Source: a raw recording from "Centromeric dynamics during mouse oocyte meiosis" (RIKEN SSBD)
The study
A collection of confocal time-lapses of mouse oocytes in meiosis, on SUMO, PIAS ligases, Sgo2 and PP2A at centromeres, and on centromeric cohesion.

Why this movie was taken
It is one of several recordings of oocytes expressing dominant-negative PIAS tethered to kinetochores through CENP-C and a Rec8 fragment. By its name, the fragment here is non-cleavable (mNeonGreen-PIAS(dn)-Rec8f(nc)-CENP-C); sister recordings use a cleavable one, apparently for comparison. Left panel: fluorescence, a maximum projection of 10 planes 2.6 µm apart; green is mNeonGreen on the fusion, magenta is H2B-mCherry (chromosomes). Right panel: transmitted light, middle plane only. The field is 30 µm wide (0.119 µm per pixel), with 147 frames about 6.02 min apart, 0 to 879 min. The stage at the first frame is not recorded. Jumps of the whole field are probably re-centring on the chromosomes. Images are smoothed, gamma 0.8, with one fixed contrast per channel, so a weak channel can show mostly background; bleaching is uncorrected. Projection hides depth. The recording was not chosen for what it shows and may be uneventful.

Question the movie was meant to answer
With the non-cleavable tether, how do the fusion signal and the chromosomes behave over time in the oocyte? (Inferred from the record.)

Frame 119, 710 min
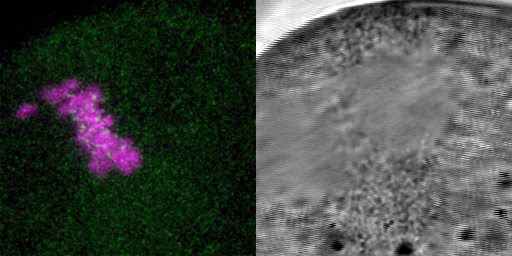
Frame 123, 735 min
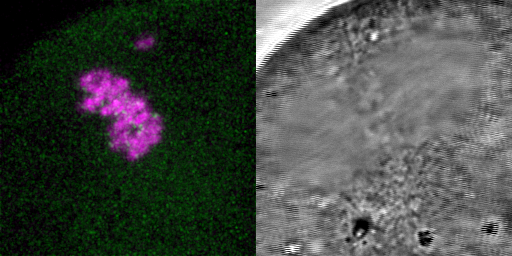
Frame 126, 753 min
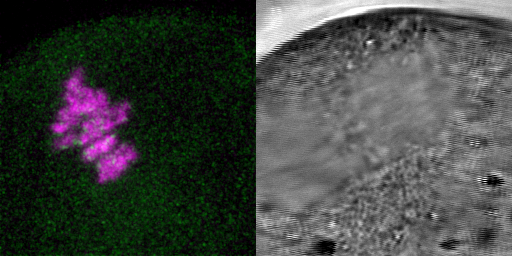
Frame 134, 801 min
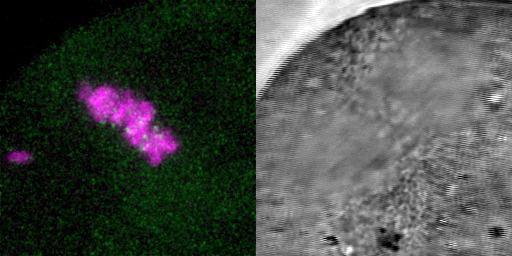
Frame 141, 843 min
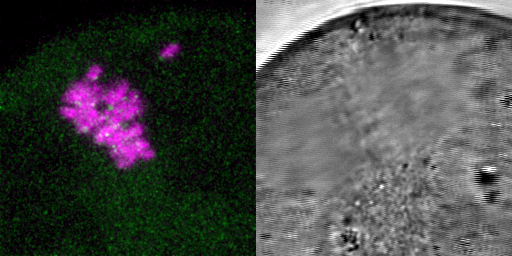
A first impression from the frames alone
At least two small chromosomes repeatedly leave the metaphase II-like plate and keep wandering for over 4 h. Seen: from 608 min, small H2B bodies (about 2.5 to 3 µm) lie off the plate on one or both flanks, with two at once in many frames (for example 650, 825, 843 and 879 min). They never settle at a pole. Known: dyads in a normal metaphase II arrest are expected to stay biorientated, while a single chromatid cannot biorient. Inference: they may be chromatids that lost centromeric cohesion early, or dyads with attachments that never stabilise. Two of three oocytes with the cleavable tether also have outliers, so the shared PIAS(dn)-CENP-C part, injection or imaging is a likelier cause than the linker. Identity is unresolved because fusion foci on the outliers are too faint.

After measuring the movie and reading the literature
Stray chromosome pieces may be separated sister chromatids
In one mouse egg waiting for its second division, one or two small chromosome pieces, with about half the DNA signal of a normal sister pair, lie off the aligned row, now on one side and now on the other, for over four hours, probably because sisters came apart too early.

In a mouse egg arrested in metaphase II each chromosome should be a dyad, two sister chromatids joined at the centromere and pulled to opposite poles, and so stay on the plate. In this oocyte, from 608 to 879 min, small H2B bodies lie off it: 45 views in 38 of 46 frames, two at once in 7, 26 on one flank and 19 on the other. That is seen. That the same bodies leave, return and switch sides is inferred from frames 6 min apart; the clearest run is 135-139, from -9.4 to +9.9 µm. Whether any rests at a pole is untested. Nothing is free at 86-101; dim bodies at 75-82 overlie the polar body.

The deciding tests are missing. Centromeres could not be counted: the green profile matches background. Raw stacks, spreads and untethered controls are not in this copy.

What can be measured is H2B share. Outliers carry 2.0-2.4% of chromosomal signal, near 1/40, while dyads of L43 carry 5.3-5.5% and meiosis I bodies 5.1-5.4%, near 1/20. This favours single chromatids, and two small bodies at once argue against one chromosome 19 dyad. Several measurements go the other way: ranges overlap at the highest threshold; L25 and L51 bodies also run low (about 3%); L6 shows intermediates between its low and high values; half-size pieces exist at frame 73 before the plate forms. Projection cannot create the bodies. It would overstate their share when the plate is edge-on, but depth loss could understate it. I put single chromatids at about 0.7.

Repeats: with this movie, 2 clear and 1 probable of 3 non-cleavable oocytes, and 1 clear of 3 cleavable. L25 ends too early, and L43 is seen face-on, which hides movement along the spindle, so it is not a clean negative. The linkers are not distinguished, and cause is untested.

The source is probably Ding et al. 2018, which I could not read; a later paper cites it for SUMO and PIAS maintaining pericentromeric cohesion after anaphase I. Early sister separation is thus the expected phenotype. Nearest opened is PMC9858517: in Rec8-depleted eggs single chromatids scatter, realign, and some cycle between sides. No new behaviour is left here, only an example in one PIAS(dn)-tethered oocyte.

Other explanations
1. Intact dyads with unstable attachment (about 0.17): needs two of the smallest dyads, or underestimated signal from depth or focus. Many metaphase II attachments are merotelic or lateral (PMC6680117, abstract). 
2. Polar-body chromosomes (about 0.05): likely for 75-82; less so after 102, as bodies occur on both flanks and next to the plate.
3. Chromosome fragments, for example from light damage (about 0.06): not excluded; some views fall below chromatid share.
4. Image artefact as the source of the bodies (below 0.02): drift, saturation and projection cannot make separate moving H2B bodies. Projection can bias their content: overlap in an edge-on plate lowers the total and overstates outlier share, which works against a chromatid reading; depth loss in the outlier would understate it. Smoothing, gamma and per-movie contrast limit comparison between movies; share of total and relative thresholds reduce this but do not remove it.
5. Separation unrelated to PIAS(dn): imaging, injection, culture or arrest (about 0.5 as the cause). No control here excludes it; L43 cannot, because it is seen face-on.
The linker: 2 clear + 1 probable of 3 non-cleavable against 1 clear of 3 cleavable (2 not assessable) does not distinguish them; the first reader's view that a shared cause is likelier is possible but untested.

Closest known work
Nearest, opened (passages): PMC9858517, live mouse eggs with Rec8 degraded: same, single chromatids scatter from the metaphase II equator, about 62% realign within 3 h, some cycle between spindle sides (stressed after actin loss); differs, cohesion removed by antibody, no PIAS(dn), chromatids identified in 3D. What is left as new: no behaviour; only an example in one PIAS(dn)-tethered oocyte, probably the source's own material. 
PMC12436617 (passages): cites PIAS/SUMO for cohesion after anaphase I; single chromatids in metaphase II with uninhibited separase, by spreads. PMC5454377 (passages): misalignment and early sister separation in aged mouse eggs. PMC8629431 (passages): single chromatids after meiosis I when centromeric Rec8 is removed. PMC6680117 (abstract only): aberrant metaphase II attachments.

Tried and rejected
Cross-validated green profile to find one centromere at one end: null in main, L6 11.4 +- 11.3, L25 10.8 +- 8.7, L51 1.8 +- 3.4; L22 25.4 +- 8.8 against control 3.7 +- 2.3 is suggestive but confounded by polar-body chromosomes; uninformative overall. Absolute area between movies: rejected, contrast is set per movie. Main frames 83-85 as dyad references: 11-17% of total, too much for one dyad, not used. L43 as a negative control for wandering: rejected on review, the plate is face-on. L6 as two clean size classes: withdrawn, intermediates exist. The first content script failed on a formatting error and was rerun.

